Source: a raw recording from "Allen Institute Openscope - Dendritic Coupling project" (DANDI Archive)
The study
Awake head-fixed mice, free to run on a wheel, watch habituated or pattern-violating visual sequences while two cortical depths are imaged at once. The project asks whether coupling between apical dendrites and cell bodies depends on how well visual input matches predictions.

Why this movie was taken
It is one of many recordings, not chosen for what it shows, and covers a blank screen then regular Gabor sequences without violations. Female mouse 655042 (Cux2-CreERT2;Camk2a-tTA;Ai93, 98 days), posteromedial visual area. Layer 2/3 pyramidal neurons express GCaMP6f (grey; brighter when calcium rises with activity). Left: nominal 50 µm, aimed at apical dendrites, may include upper somata. Right: nominal 150 µm, aimed at cell bodies. Bright cells can ghost at the same spot in the other panel; contrast is set separately. Blank 0-9.9 s; Gabor sequences 9.9-50.1 s (four 0.3 s images then 0.3 s blank, every 1.5 s). Running averages 12-50 cm/s per 2.5 s bin, with no stationary bin. Motion-corrected and denoised by the authors; three raw frames (9.5 Hz) averaged per frame, about 0.32 s each, so single Gabor images are barely resolved. Fixed contrast, gamma 0.7; scale not recorded; view may be rotated or mirrored.

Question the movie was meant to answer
How does calcium signal in each plane behave during blank screen and regular Gabor sequences, and do the two planes vary together?

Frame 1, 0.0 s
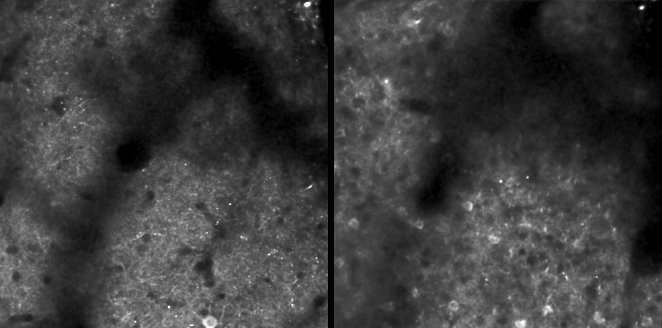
The tissue is layer 2/3 of a higher visual area, where pyramidal neurons gather feedback and other long-range input on apical tufts near the pia, and much local and feedforward input on dendrites closer to their cell bodies. Spikes open voltage-gated calcium channels in the soma and can propagate back into the dendrites, while NMDA receptors and local dendritic spikes can raise calcium in a branch alone. GCaMP6f reports both, outlasting the spikes by several hundred milliseconds. The experiment will ask whether the two depths rise together once predictable Gabor sequences replace the blank screen.

The shallow plane is mostly a fine mesh of neuropil with bright puncta and one short bright process, probably dendrite, though axons of labelled cells also contribute. A ring-shaped soma at its edge shows that upper layer 2 is included; its nucleus is dark because GCaMP6f is largely excluded. In the deeper plane a few somata stand out as rings among many dim, round profiles, consistent with sparse firing although the mouse is running. Baseline brightness also reflects expression, so one frame cannot establish activity. Blood vessels absorb light and shadow both planes. The bright corner object, matched across depths, may be a ghost and is no evidence of coupling.

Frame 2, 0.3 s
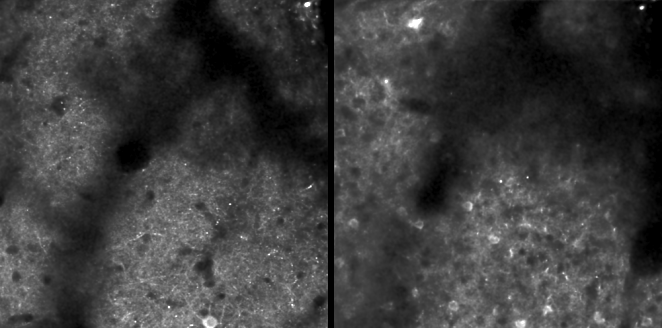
One neuron in the deeper plane has raised its calcium sharply while the screen is still blank. At the upper edge of that field, a compact cell that was only partly bright a third of a second ago now glows across its whole irregular profile. A rise this fast and this confined fits a burst of action potentials opening somatic calcium channels, with GCaMP6f summing the calcium from closely spaced spikes. It was already brighter than its surroundings, which resting indicator content could explain as easily as earlier spiking. The glow probably hides the dark nucleus because the signal approaches the display limit, so its peak cannot be judged.

No stimulus drives this, so the input is presumably internal, perhaps related to running, but one event cannot show that. Neighbouring somata hold steady, with only a faint rise in a soma farther away, and the shallow neuropil and its bright process show no matching rise. This cell's tuft may lie outside the shallow field, so its silence does not demonstrate uncoupling.

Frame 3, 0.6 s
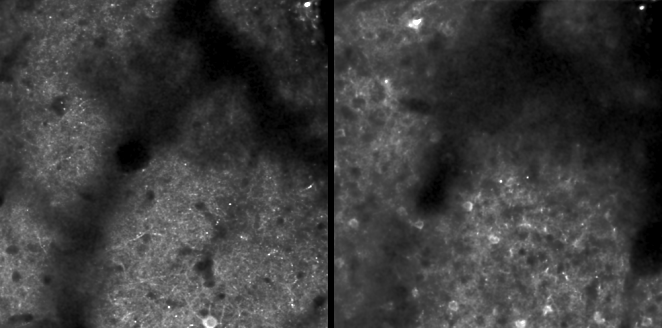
The neuron that fired at the upper edge of the deeper plane still holds high calcium, with at most a slight dimming of its glow. GCaMP6f signal typically falls by half within a few hundred milliseconds after a brief burst in cortical neurons, so a cell this bright one interval later has probably either kept spiking or accumulated enough calcium that pumps and exchangers have yet to clear it. Because its signal sits near the display limit, a modest decline could be hidden, and these frames cannot separate the two.

No second cell joins it. The other ring-shaped somata and the surrounding neuropil stay level, so running on a blank screen is not recruiting the visible population together at this moment. In the shallow plane the short bright process also keeps its brightness, as it has since the start, which suggests high indicator content or sustained calcium rather than a brief dendritic event. The two depths still show no shared rise.

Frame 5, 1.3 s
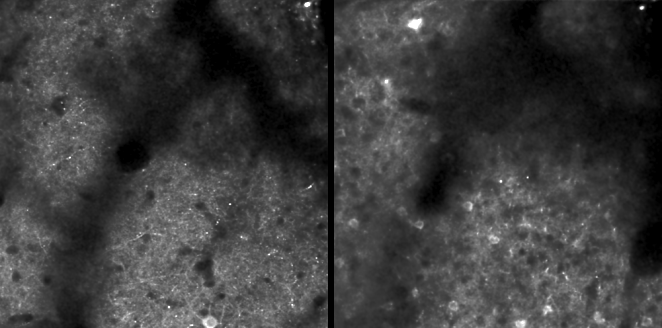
The bursting neuron at the upper edge of the deeper plane appears to fire again. Its glow slips slightly by 0.9 s, leaving an uneven profile, then fills the whole cell body again by 1.3 s. Because extrusion and buffering can only lower calcium, a rebound needs new entry, most likely through channels opened by another group of spikes. The signal had not returned to baseline, so the new calcium probably adds to what was left from the earlier burst. This favours repeated spiking over slow clearance alone as the reason the cell has stayed bright, although the display limit still hides the true size of each peak.

Nearby ring-shaped somata and the deeper neuropil show no comparable rise. In the shallow plane the mesh and the short bright process stay level, but a thin beaded process, an axon or fine dendrite, is slowly gaining calcium, standing out about half again as strongly as at 0.6 s. Its gradual climb does not follow the neuron's bursts, so it need not belong to the same cell. With the screen blank and the mouse running throughout, a general arousal or running signal alone would not readily explain such selective activity. Local or long-range input particular to each cell probably also contributes.

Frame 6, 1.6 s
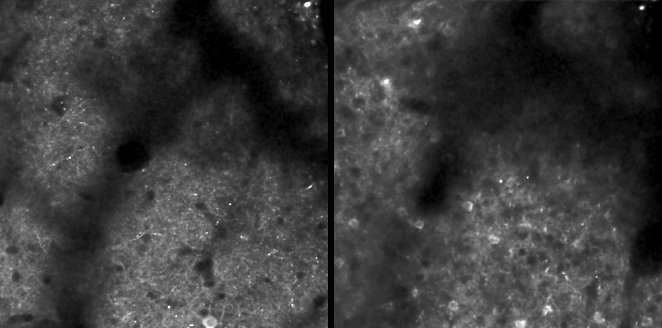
The bursting neuron at the upper edge of the deeper plane is now clearing its calcium. Within a third of a second its evenly filled profile shrinks to a patchy one, with the lower part of the cell much dimmer. A fall this fast suggests that spiking has slowed or stopped, letting pumps, exchangers and buffers lower calcium while GCaMP6f releases it. It also supports repeated spiking, rather than slow clearance, as what kept the cell bright earlier.

Below it, a second compact structure, already bright, brightens modestly and spreads into its immediate surroundings. This could be a small calcium rise in a soma or a dendrite cut in cross-section. Because the two structures change in opposite directions, a shared running signal explains them poorly, although a slight depth shift as the mouse runs could contribute to both. The surrounding neuropil and the shallow plane's short bright process hold steady, while the thin beaded process keeps the calcium it has gained. That process rises slowly and on its own schedule, so it does not amount to a joint rise with either deeper cell.

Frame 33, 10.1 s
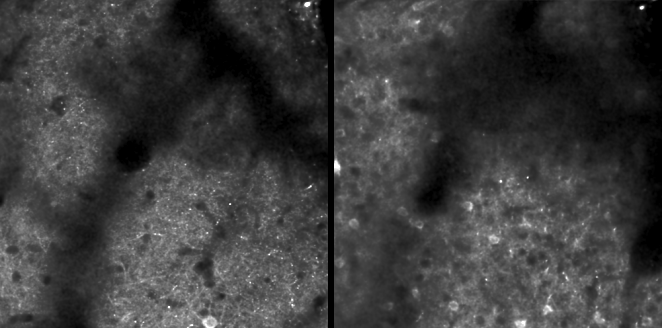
Before the Gabors begin, the two depths have risen together. At 2.8 s several knobbly dendrite segments around the shallow vessel shadow gain calcium within one frame, peak by 3.2 to 3.5 s and fade by about 5 s. A compact spot in the deeper plane, near where these segments appear to converge, follows the same course. The shallow plane is dim and flat at that spot, so it is no ghost. The set fits one neuron's tuft branches and apical trunk, filled by back-propagating spikes or a broad dendritic spike; its soma is not identified. In layer 5 of V1, sibling tuft branches are similarly synchronous, and nearly all tuft events also appear in the soma [PMC6974354].

The upper structure of the deeper plane, strongly active from 1.9 s, flares again at 2.8 s with a ring-shaped soma beside the vessel, so several cells may share input then. This happens on a blank screen, so no image is needed.

A neuron cut off by the field's edge then fires in bouts, at 6.3 s, weakly at 8.2 s, strongly at 9.1 s and again by 10.1 s. Only the last follows Gabor onset, so it cannot be assigned to the stimulus. The upper-edge neuron is back to a faint, patchy profile.

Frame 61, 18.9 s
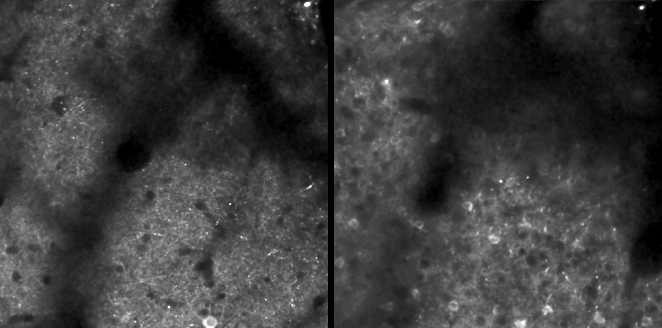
Deeper-plane neurons respond or fire by chance soon after the Gabors start: at 10.7 to 11.0 s the upper structure, a branching cell and a soma near the lower border all gain calcium. Others follow, including a soma beside the vessel shadow together with the edge-clipped neuron at 13.2 s, and the lower-border soma at 14.8 and 15.8 s. The upper structure then flares at 17.7 s, fills a soma-sized patch at 18.0 s and shrinks back over the next 0.9 s, as expected of a short spike burst followed by calcium extrusion and GCaMP6f unbinding. Its two bursts fall at different points in the sequence, and it also fired during the blank, so neither can be credited to an image.

Meanwhile the neuropil of both planes has begun to brighten and dim about twice per 1.5 s sequence, by roughly 2-3% in the shallow mesh and 1% in the deeper one. Its steady phase suggests many small axons and dendrites following the images, though a running rhythm or shared out-of-focus light could contribute. The shallow dendrites active at 2.8 s stay quiet during these somatic bursts, and the edge-clipped neuron is now quiet.

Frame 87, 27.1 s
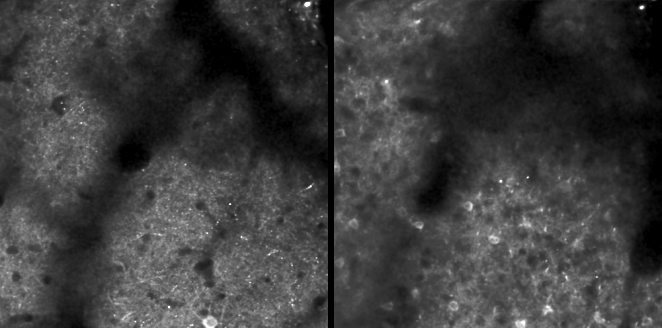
Deeper-plane neurons continue to fire briefly, now often in pairs or small groups. The upper structure and the border-clipped neuron flare together at 24.0 to 24.3 s. A neuron in the lower patch flares at 25.2 s, stays bright at 25.5 s and has cleared most of its calcium by 25.8 s. At 26.2 s the upper structure flares again, this time with a different border-clipped cell farther along the same edge and a weaker rise in a soma near it, while the first border cell stays dim. All dim sharply by 26.5 s, which fits short bursts; the tissue is laterally stable, so movement is a weak explanation. Shared local input could link them, but coincidences are expected when a cell fires this often.

The upper structure's flares begin early in a sequence at 17.7 s, about 0.9 s into one at 24.3 s and near the gap at 26.2 s, weakening the case for response to a fixed Gabor position. A ring-shaped soma beside the vessel shadow rises at 25.2 s and again at 26.2 s, so its longer glow reflects repeated spiking. The neuropil of both planes keeps its small rhythm, while the shallow dendrites stay level.

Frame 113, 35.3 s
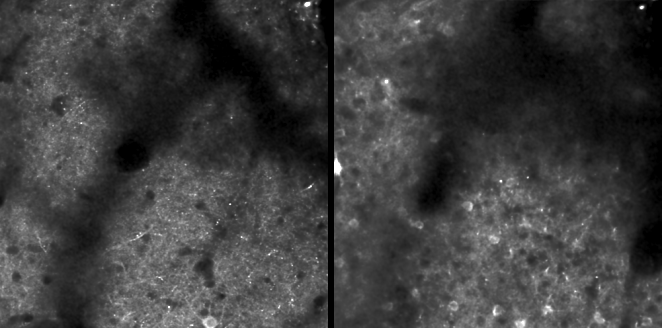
The dendrites that lit up during the blank have had a second large calcium transient, again shared across depths. They rise slightly at 32.2 s, strongly at 32.8 s and peak at 33.7 s, along two knobbly segments on either side of the vessel shadow, a small spot near them and segments at the lower border. All fade together, steeply by 34.0 s and then slowly, leaving a faint residue at 35.3 s. The compact deeper spot near their convergence rises and falls with them. A repeat of the same set strengthens the view that they are branches and trunk of one neuron, probably invaded by back-propagating spikes or engaged in a broad dendritic spike. Separate neurons with common input remain possible.

The first small rise coincides with a group event: at 32.2 s the upper structure, the second border cell and three other deeper somata gain calcium, and the lower-patch neuron follows at 32.8 s. Yet at 27.7 s the upper structure and both border cells fired without these dendrites, so the coupling is selective. The first border cell also fires at 33.4 s, during the dendritic event, and at 35.0 to 35.3 s, after it. The transient spans more than one sequence, so no image can be credited.

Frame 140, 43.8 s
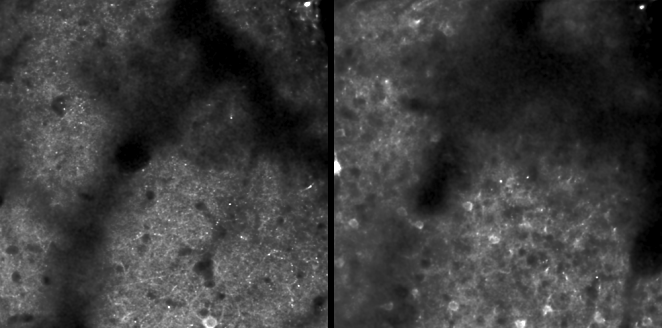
The upper structure has been through its longest active period, holding raised calcium from about 36.6 to 42 s. New bursts near 37.2, 38.1 and 39.7 s arrive before the last has cleared, so calcium accumulates. The border-clipped neuron and two other somata rise together at 38.1 s, and the second border cell joins the upper structure at 39.7 s.

The border-clipped neuron is now firing in bouts again. It has a modest glow at 42.6 s that fades almost to background by 43.2 s, then flares by 43.5 s and stays near the display limit at 43.8 s. Fade then abrupt rise fits a small spike group, calcium clearance, then a stronger burst with new calcium entry. The new flare comes about 0.6 s into a sequence, whereas those at 35.0 and 38.1 s fell near a sequence's end, giving no support for response locked to one image.

The shallow dendrites have lost their 35.3 s residue, and none joins even this long somatic episode, so strong firing in the upper structure is not enough to engage them. A single shallow punctum brightens slowly from about 39 to 42 s, perhaps a bouton or spine with local calcium entry. Both neuropils keep their small shared rhythm.

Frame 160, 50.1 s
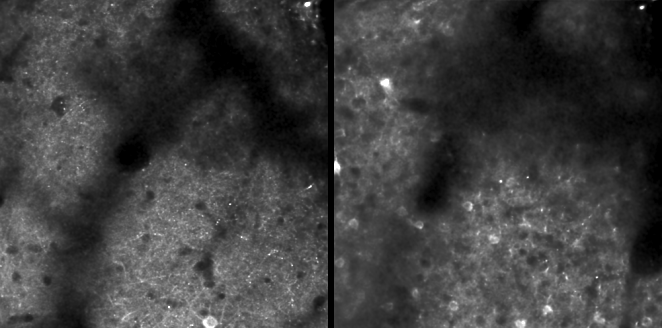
Deeper-plane neurons fire almost together twice more. At 48.2 s the upper structure, the ring-shaped soma beside the vessel and, weakly, the border-clipped cell gain calcium. The upper structure clears it through 49.2 s while the border cell returns to a low level. Both then rise by 49.5 s, peak at 49.8 s and decline by 50.1 s, which fits new bursts followed by calcium clearance. Steady neighbours make a depth shift unlikely. The pair also coincided near 24.3, 27.7 and 38.1 s, but each is so often active alone that their signals show almost no overall correlation, so chance is enough to explain it. The second border cell, which tends to fire only when the upper structure does, is silent this time.

At its peak the upper structure fills a soma-sized body that tapers toward the vessel shadow, which favours a cell body with a proximal process over a dendrite in cross-section.

The border-clipped cell's rise again comes about 0.6 s into a sequence, as at 43.5 s, but its flares at other phases and during the blank keep visual locking unproven.

In the shallow plane the punctum that brightened near 41 s has faded over several seconds, and no dendrite joins these bursts. The neuropil still fluctuates together across depths, but the large dendritic event does not return.

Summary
Layer 2/3 pyramidal cells raise calcium when spikes open voltage-gated channels, while their dendrites can also gain calcium through back-propagating spikes, NMDA receptors or local spikes. Here most deeper-plane somata were quiet and a few fired briefly, alone or in small groups. An upper-edge cell burst in the blank (0.3-1.3 s), then fell silent apart from a small rise at 9.1 s. The upper cell below it fired strongly at 1.9-3.5 s, near 11, 18, 24, 26, 28, 32, 48 and 50 s, and almost continuously from 36.6 to 42 s. A border-clipped cell fired near 6, 9-10, 13, 24, 28, 33, 35, 38, 43 and 50 s. In the shallow plane, the same dendrite segments glowed together twice, at 2.8-5 s and 32.2-35 s, with a matching spot in the deeper plane. The neuropil of both planes fluctuated by a few per cent throughout.

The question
Both planes are active in both conditions. Deeper somata show about as many sudden rises per second in the blank as during Gabors, and the dendritic event occurs once in each, so Gabors are not required. The planes do vary together in two ways. First, the dendrites and a compact deeper spot, probably one neuron's tuft and trunk, rise in the same frames (correlation about 0.9); the shallow plane is flat at that spot, so ghosting does not explain it. Second, the neuropil of the two planes rises and falls together frame by frame (about 0.8), in blank and Gabors alike, although shared light between planes may add to this. Most somatic bursts have no visible dendritic partner: the upper cell fires through 36.6-42 s without the dendrites. Unmatched cells, ghosting, only two dendritic events and one short blank prevent a general measure of coupling.

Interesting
First, both dendritic events begin as the upper cell flares, and at 32.2 s four other somata rise too. This may mean that the tuft is engaged when local input is shared, but two events cannot show it, and the upper cell often fires without them. In layer 5 of V1, nearly all tuft events also appear in the soma, whereas many somatic events fade before the tuft [PMC6974354]. Tracing these branches in a structural stack and recording their soma would separate back-propagation from local spikes.

Second, during Gabors the neuropil pulses twice per 1.5 s sequence with steady phase, by roughly 2-3% in the shallow mesh and 1% in the deeper one. This could be input following the images. I am fairly sure of the rhythm but not its cause: another session from this mouse and one from a stationary mouse lack it. Unaveraged frames aligned to image times, with running regressed out, would test it. The upper cell's bursts show no reliable preference for one part of the sequence.

Third, a second border cell fires almost only when the upper cell does (26.2, 27.7, 32.2 and 39.7 s), whereas the first border cell's coincidences with it are no more than chance. The former may reflect shared input; longer recordings with shuffled controls would help.

